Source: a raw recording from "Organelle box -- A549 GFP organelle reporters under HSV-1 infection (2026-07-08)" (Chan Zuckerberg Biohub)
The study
Live human lung adenocarcinoma A549 cells, each well carrying one GFP-tagged organelle marker, are filmed uninfected or with mCherry-tagged herpes simplex virus 1 (HSV-1) at MOI 3, on a spinning-disk confocal.

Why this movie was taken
It is one field of an archive collection pairing organelle reporters with label-free phase, virus and DNA signals; it was not picked for what it shows and may be uneventful. This is well B1, virus added. For this marker there are 32 infected fields (B1, C1) and 18 uninfected fields (A1, D1). Top left: GFP-SEC61B, endoplasmic reticulum, maximum projection that may not span the whole cell depth. Top right: phase reconstructed from brightfield, one plane. Bottom left: viral mCherry, which fills infected cells, one plane. Bottom right: Hoechst (DNA), one plane. Seven frames, at 0, 3, 6, 9, 12, 15 and 18 h after virus addition; 0.351 µm per pixel. Cells can move, divide or detach unseen between frames. Contrast is fixed, fluorescence gamma 0.7; bright parts can saturate. No bleaching, drift or focus correction.

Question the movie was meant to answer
Do the ER marker, cell shape, DNA stain and viral mCherry signal change over 18 h after virus addition, and if so when, how and in which cells?

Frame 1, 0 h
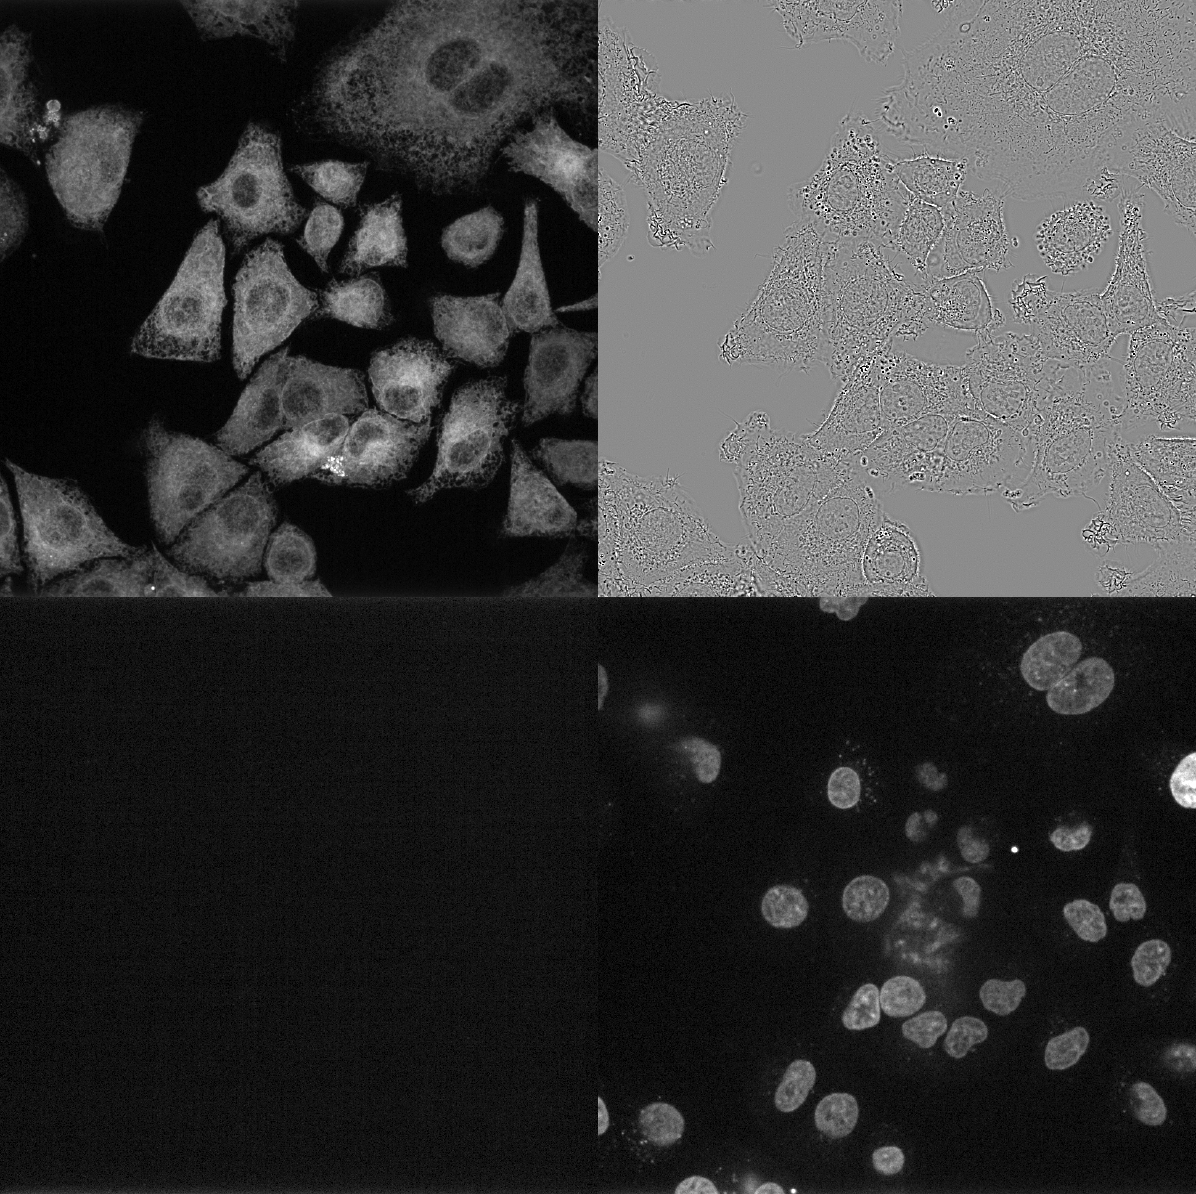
These are human A549 lung adenocarcinoma cells whose ER carries GFP-SEC61B, a tail-anchored subunit of the channel that passes new proteins into or across the ER membrane. The ER is continuous with the nuclear envelope, so the marker outlines nuclei as well as the cytoplasmic network. From other work, HSV-1 capsids dock at nuclear pores and release DNA into the nucleus, where viral genes are expressed and genomes copied; new capsids then bud through the nuclear envelope, and viral glycoproteins are made at the ER. The experiment asks whether that takeover visibly changes ER, chromatin and cell shape, with mCherry reporting viral gene expression.

At 0 h the cells look largely unperturbed. Most are spread and attached in loose islands, with ER dense around the nucleus and thinning into a lacy periphery. One very large cell is binucleate, and reporter level differs between cells. Most nuclei are oval with finely textured chromatin, though some are lobed; diffuse Hoechst-stained material within the central island is probably debris or out-of-focus DNA. A few compact, granular cells precede any plausible late viral effect. No cell shows mCherry above background, so reporter expression has not begun, which does not exclude virus binding or entry.

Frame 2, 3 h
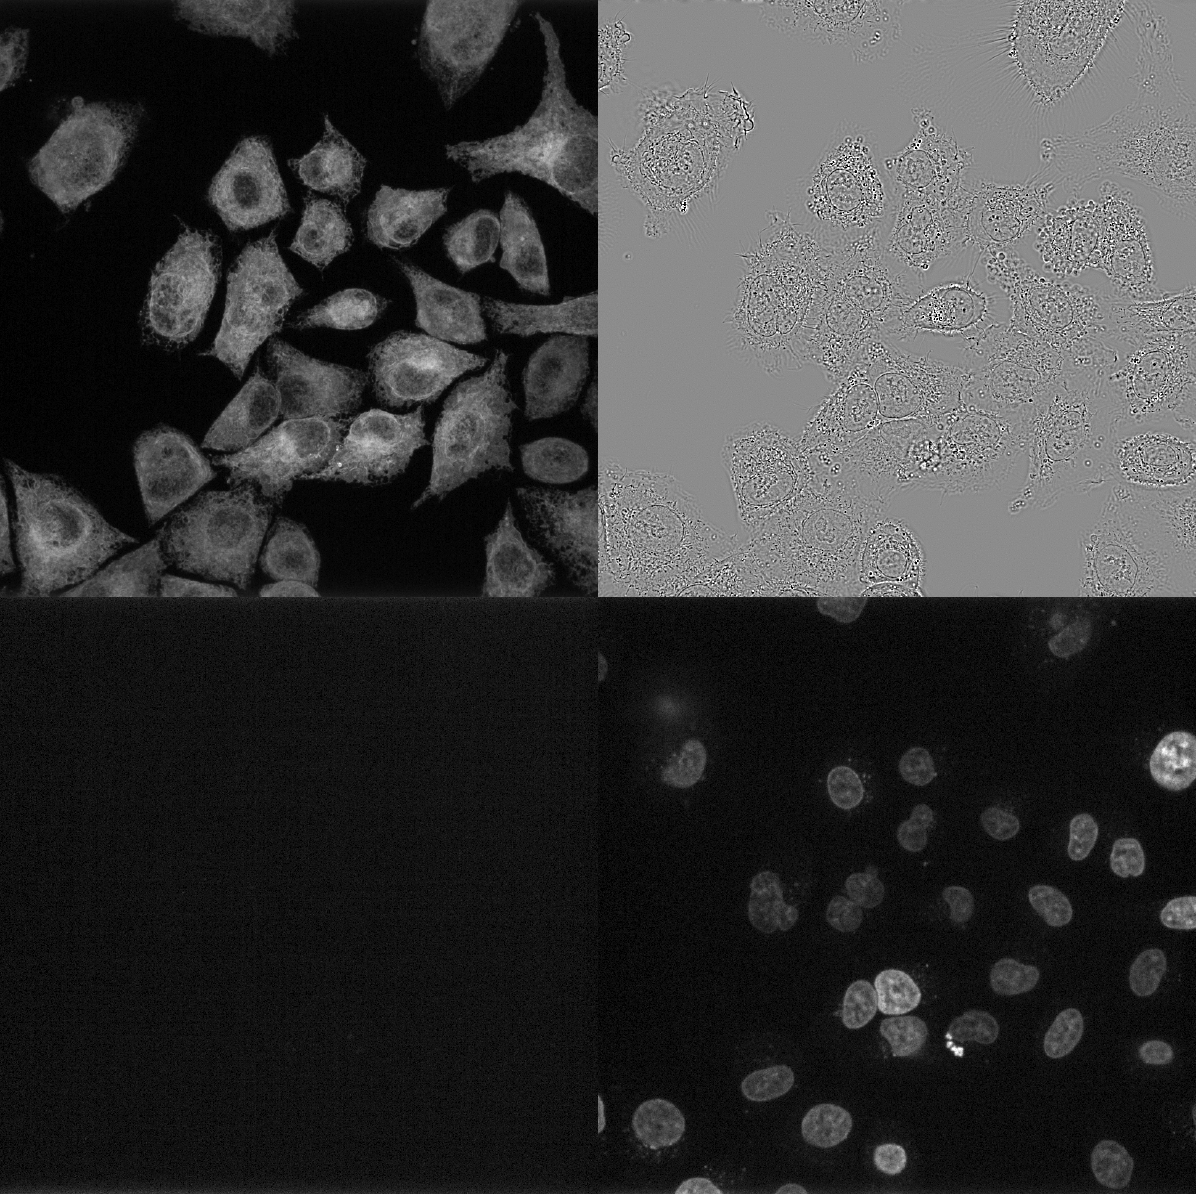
Infected-cell mCherry has still not risen above background, so any virus that has entered has not yet made detectable reporter. Early viral transcription could already be under way, since promoter timing and fluorophore maturation both delay the signal.

The cells themselves are motile and many have pulled in: the area covered by SEC61B-marked ER falls from about 52% to 45% of the field. A triangular cell at the island's left edge has become oval, with fine processes left at its margin, and neighbours are narrower and more separate. Their ER retracts with the cell edge but remains a perinuclear mass with a lacy rim. The giant binucleate cell has probably contracted into the compact cell now at the same edge of the field. Uninfected cells spread slightly over these three hours, but other infected fields change little, so retraction this early cannot firmly be assigned to HSV-1.

In the oval cell and its neighbour, round nuclei have become multilobed or paired. Faulty mitotic exit between frames is one possibility, nuclear folding another; lobed and paired nuclei also occur in uninfected fields. Hoechst dims, as it does to varying degrees without virus. The diffuse Hoechst material has gone, consistent with loose or out-of-focus debris.

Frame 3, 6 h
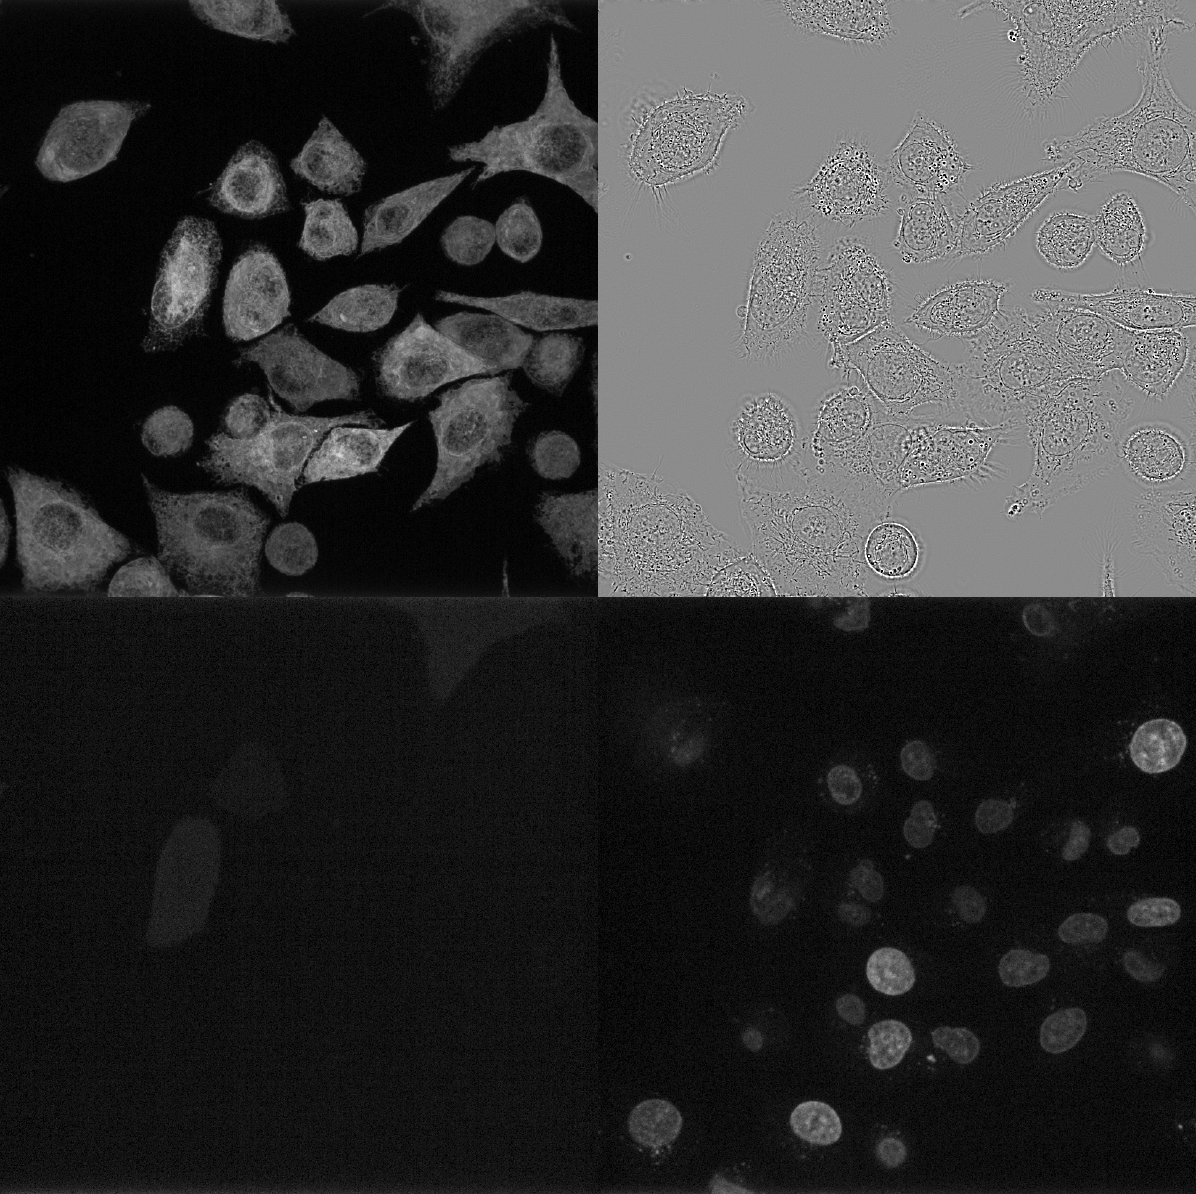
Viral gene expression has now become detectable in a few cells, and chromatin is already moving in them. mCherry fills the oval cell at the island's left edge, is fainter in its upper neighbour, and marks a large spread cell at the top. In that spread cell the nucleus in view has a Hoechst-poor interior and bright rim, and the upper neighbour's nucleus has dark pockets, as expected if replication compartments are starting to expand. Staggered onset is usual: at MOI 5 in Vero cells, reporter onsets differed by more than 3 h (PMC5671993).

In the oval cell and its upper neighbour, SEC61B-marked ER has become denser beside or around the nucleus, with a lacier rim. The virus may be redistributing the ER, though retraction or thickening would also concentrate it in projection. The adjacent cell with paired nuclei remains negative, so nuclear shape does not track the reporter.

Retraction is now field-wide and ahead of the reporter: ER covers about 38% of the field, down from 52% at 0 h, and several mCherry-negative cells have rounded. Uninfected cells spread over the same period while a second infected well contracts, so this goes with virus addition, through early infection or something in the inoculum. The rounded cells' nuclei look small or blurred, partly because they may have left the plane.

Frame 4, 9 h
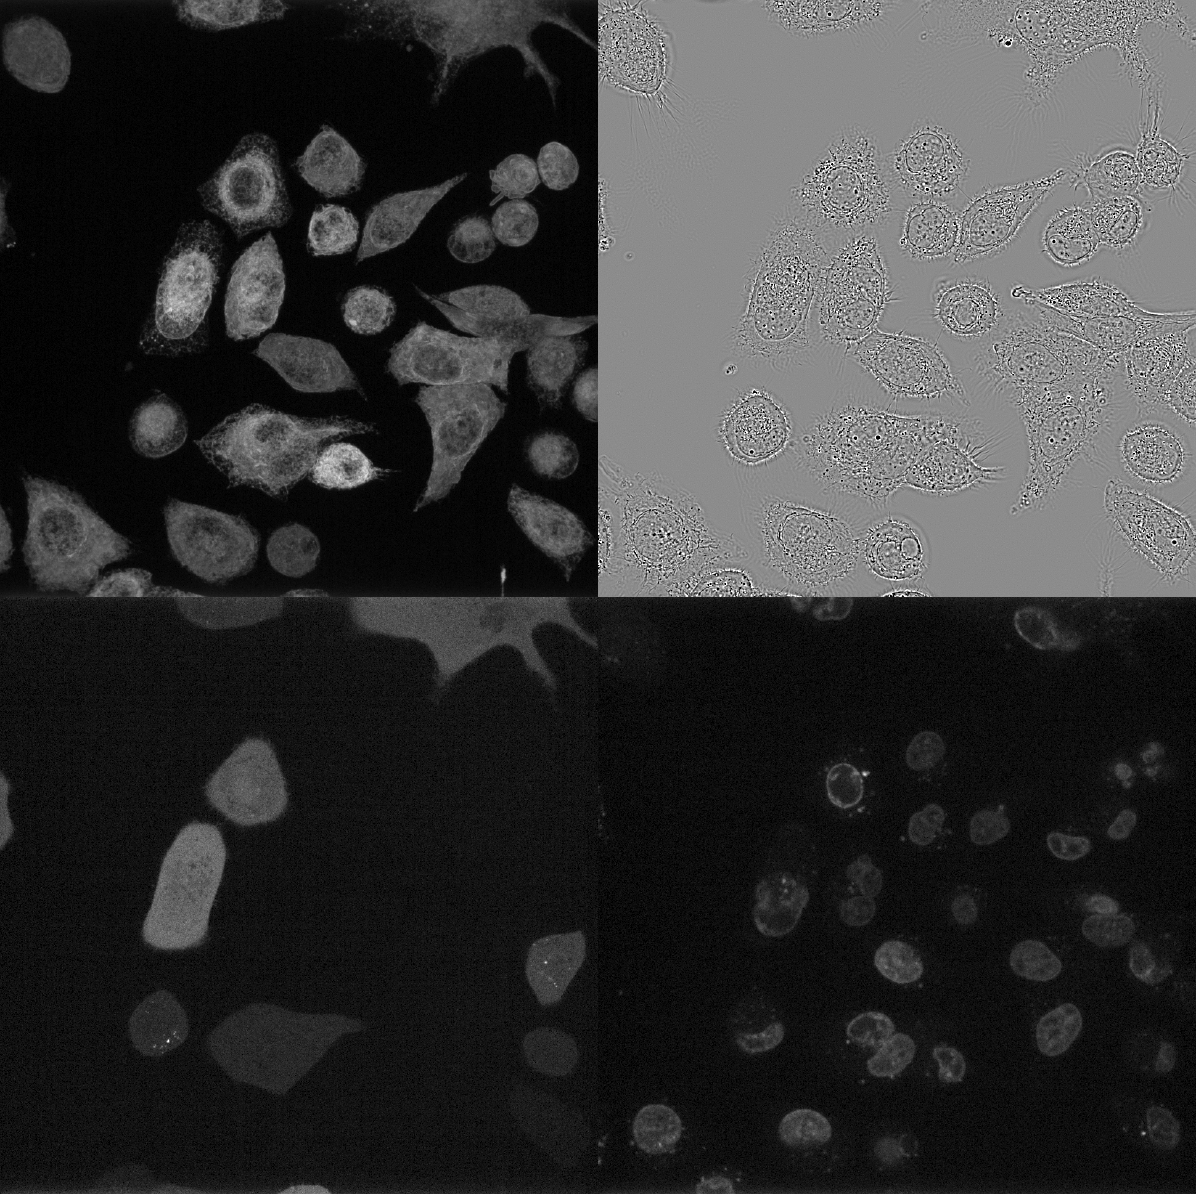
Viral gene expression is rising and spreading through the field, and nuclear remodelling is now plain. mCherry has strengthened in the three cells already positive, and now also marks a round cell at lower left, the lacy spread cell beside the central island and several right-edge cells. Late onset could reflect slow first infection or, less certainly at 9 h, secondary spread.

In the oval cell's upper neighbour, chromatin has moved to a thin peripheral ring around a Hoechst-poor interior; the oval cell's enlarged nucleus and the round cell's crescent are similar. Growing HSV-1 replication compartments push host chromatin outward (PMC6832731), probably the process here. Two mCherry-negative cells show it too: a small round cell at upper right has pocketed chromatin, and a compact ER-rich cell beside the lacy one has a hollow nucleus. Lack of reporter therefore does not mean lack of infection.

SEC61B concentrates around the oval cell's and its upper neighbour's nuclei, while mCherry still fills their wider footprints. ER redistribution within the cell is therefore likelier than simple retraction, although thickness still contributes.

The lacy cell now has two nuclei within one mCherry-filled outline, where a small round cell overlay it at 6 h: fusion or overlap. A spread cell at upper right has been replaced by two small round cells with several small nuclear bodies, possibly from an abnormal division.

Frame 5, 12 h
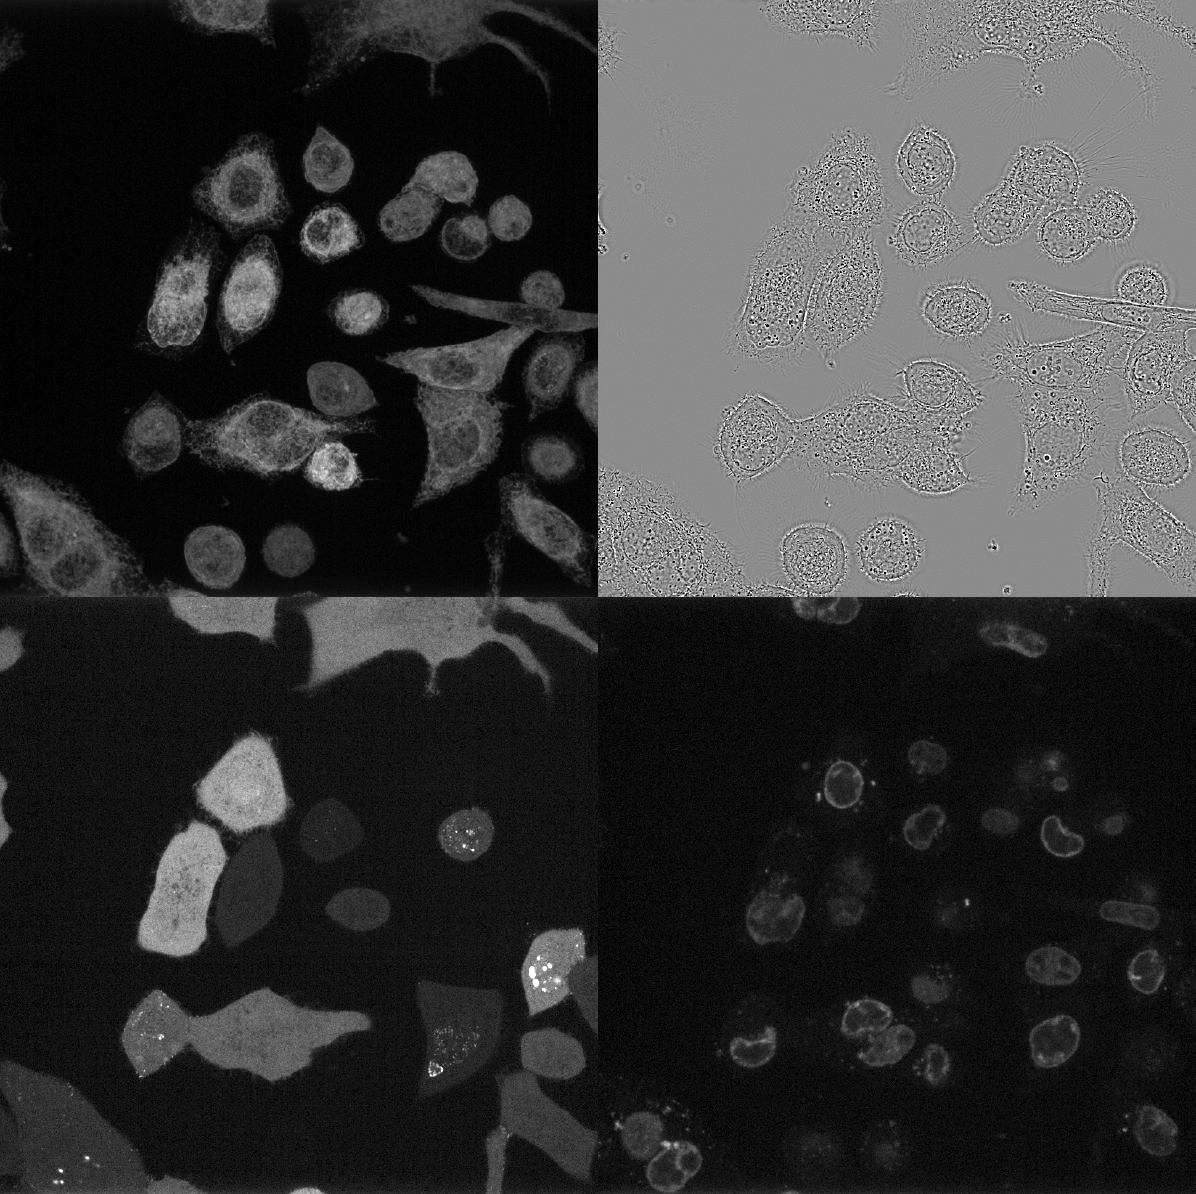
Infection now involves most of the central group, and nuclear remodelling follows it into newly positive cells. mCherry rises sharply in the first positive cells and appears in several others, including the oval cell's paired-nucleus neighbour. The staggered onset now fits secondary spread better than at 9 h, but slow first infection remains possible.

The small round upper-right cell whose chromatin was already pocketed at 9 h has now switched on mCherry and carries a full crescent of peripheral chromatin, so here nuclear change came before detectable reporter. A faintly positive central cell has a hollow nuclear ring, and the compact ER-rich cell keeps its hollow nucleus while still negative. Replication compartments can evidently expand while reporter is low or absent.

As the paired-nucleus neighbour switches on, its SEC61B draws into a dense central mass while mCherry fills the wider footprint, strengthening the case for ER redistribution.

Bright mCherry puncta have multiplied in some cells, probably in lysosomes, where mCherry resists degradation; aggregates or ingested debris are alternatives. Several rounded cells remain negative. The large lower-left cell, negative at 9 h, now shares one mCherry-filled outline with the hollow nucleus of a neighbour that was separate and faintly positive; fusion or overlap would explain it.

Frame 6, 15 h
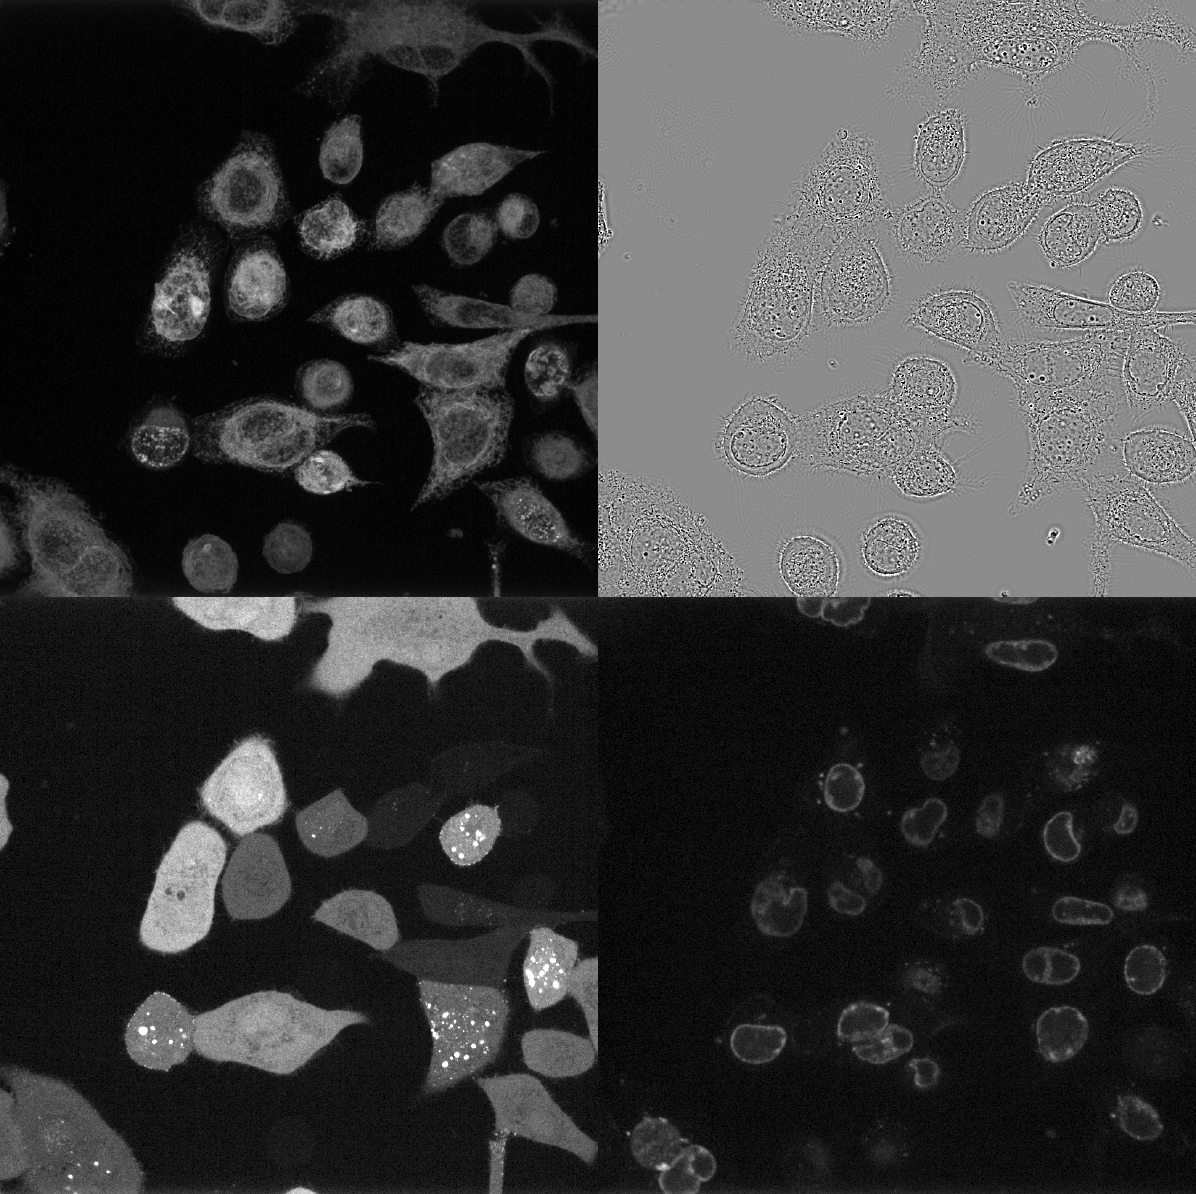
Infection is now reshaping the ER itself, above all over nuclei whose chromatin has been displaced, while viral expression reaches most remaining cells. SEC61B gathers into coarse clumps in the oval cell, the round lower-left cell and a right-edge cell, and granules in a lower-right cell. In the round lower-left cell about three-quarters of this granular signal lies over the nucleus, inside its ring of peripheral chromatin, and in the right-edge cell nearly all the bright ER does. Reorganised or infolded nuclear envelope is therefore at least as likely as collapse of the outer network, though a projection cannot separate membrane above the nucleus from membrane within it. mCherry bleed-through does not explain it: mCherry puncta carry no matching SEC61B signal.

Chromatin displacement advances too: the round lower-left cell's crescent opens into a hollow ring, and faintly positive spread cells at right now show peripheral chromatin, one with a band across its nucleus. This is consistent with growing replication compartments.

Two rounded upper-right cells re-spread into elongated shapes as faint mCherry appears, so their earlier rounding was reversible rather than terminal detachment. A few other rounded cells remain essentially negative. Puncta enlarge in several cells, as lysosomal accumulation would predict, though aggregation remains possible.

